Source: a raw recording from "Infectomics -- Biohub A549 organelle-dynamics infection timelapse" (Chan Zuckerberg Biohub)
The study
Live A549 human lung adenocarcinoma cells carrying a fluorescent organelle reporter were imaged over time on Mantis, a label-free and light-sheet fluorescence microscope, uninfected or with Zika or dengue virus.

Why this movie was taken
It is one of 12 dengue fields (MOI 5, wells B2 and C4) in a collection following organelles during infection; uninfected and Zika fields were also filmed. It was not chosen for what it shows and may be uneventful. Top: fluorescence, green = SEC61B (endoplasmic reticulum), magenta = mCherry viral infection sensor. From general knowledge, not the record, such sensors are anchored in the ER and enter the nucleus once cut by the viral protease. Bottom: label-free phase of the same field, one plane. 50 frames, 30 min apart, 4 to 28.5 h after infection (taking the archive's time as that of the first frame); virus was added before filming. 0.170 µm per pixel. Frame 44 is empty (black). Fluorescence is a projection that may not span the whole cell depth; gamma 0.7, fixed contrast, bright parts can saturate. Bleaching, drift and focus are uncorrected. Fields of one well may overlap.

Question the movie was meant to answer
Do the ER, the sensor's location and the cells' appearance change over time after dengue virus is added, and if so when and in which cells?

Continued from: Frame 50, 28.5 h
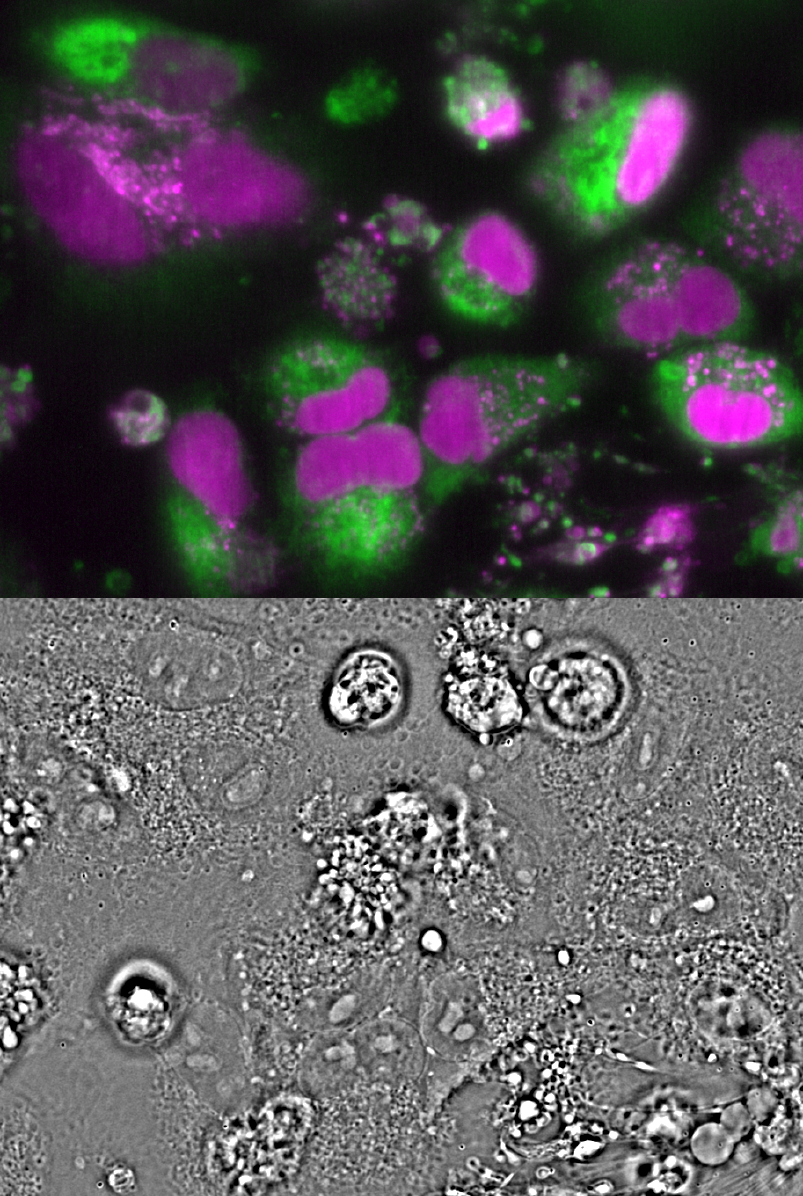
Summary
Dengue translates and copies its genome on ER membrane, which SEC61B marks; the sensor should send mCherry into the nucleus once NS2B-NS3 cuts it. At 4 h the cells had a broad ER mesh, mCherry in juxtanuclear puncta (probably lysosomes, also present in uninfected cells) and nuclei almost free of it. From about 6.5-7.5 h nuclear mCherry rose cell by cell, and by 14 h nearly all sensor-positive nuclei were filled, to very different levels: about sixfold up in the flank cell, only twofold in its large, late neighbour. Meanwhile the sheet spread by ruffling and closed most of its gap. Cells still cycled: three divided, at about 10.5-11.5, 16-17 and 17-17.5 h, each dispersing nuclear mCherry and then refilling daughter nuclei.

From about 15 h cells blebbed, fragmented and sometimes swelled, consistent with apoptosis followed by secondary necrosis. Deaths accumulated from 20 h to the end, reopening spaces in the sheet. At 28.5 h survivors, including the two with the brightest nuclei, stood among corpses, several with compact SEC61B beside the nucleus.

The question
Largely yes. The sensor's location clearly changes: nuclei are low in mCherry at 4 h, rising from about 6.5 to 11 h and filled at 14 h in nearly all sensor-positive cells. In two uninfected fields nuclei stay dark to 28.5 h, while two other dengue fields of the same well fill in the same way. This supports protease cleavage rather than a free mCherry pool growing with time, and the onset matches the roughly 8 h reported for a similar reporter [PMC9640912]. Appearance also changes, with deaths from about 15 h and many corpses at 22 and 28.5 h; the uninfected fields show no such wave. The ER answer is weaker. SEC61B becomes more concentrated in juxtanuclear patches from about 14-15 h, strongest near 15-21 h, and somewhat more than in uninfected fields. Other work describes perinuclear ER gathering in flavivirus infection [PMC10754076], but focus, cell shape and few fields leave viral remodelling probable rather than shown. A viral stain is needed to say which individual cells are infected.

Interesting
1. Mitosis releases nuclear mCherry, and daughters refill within about 30 min (11.5, 17, 17.5 h). In uninfected fields daughters' nuclei stay dark, so the importable pool is probably sensor cut before division, which is shared out and does not mimic activation (fairly sure). Test: follow divisions with an uncleavable sensor and with a protease inhibitor added before or after the nuclei fill.

2. Nuclei bend or lobe around puncta and dense ER without losing mCherry (19.5, 25, 28.5 h). Lobed and paired nuclei also occur at 4 h and in uninfected cells, so only the deep indentation by dense ER and puncta might be viral (uncertain): centrosome-directed microtubule pulling, mitotic legacy or viral ER crowding. Test: label centrosomes, lamin and viral NS3, depolymerise microtubules, and score indentation against uninfected cells.

3. Nuclear mCherry does not predict death: the two brightest cells survive to 28.5 h, another bright one dies at 21 h, dimmer ones die at 24 and 26.5 h, and a sensor-poor cell died at 15 h. Infection probably raises the death rate of the whole sheet, while crowding, bystander signals or each cell's sensor supply blur the link (moderately sure; few cells). Test: add a caspase reporter and viral RNA staining, block caspases, and compare death timing with viral RNA in the same cells.

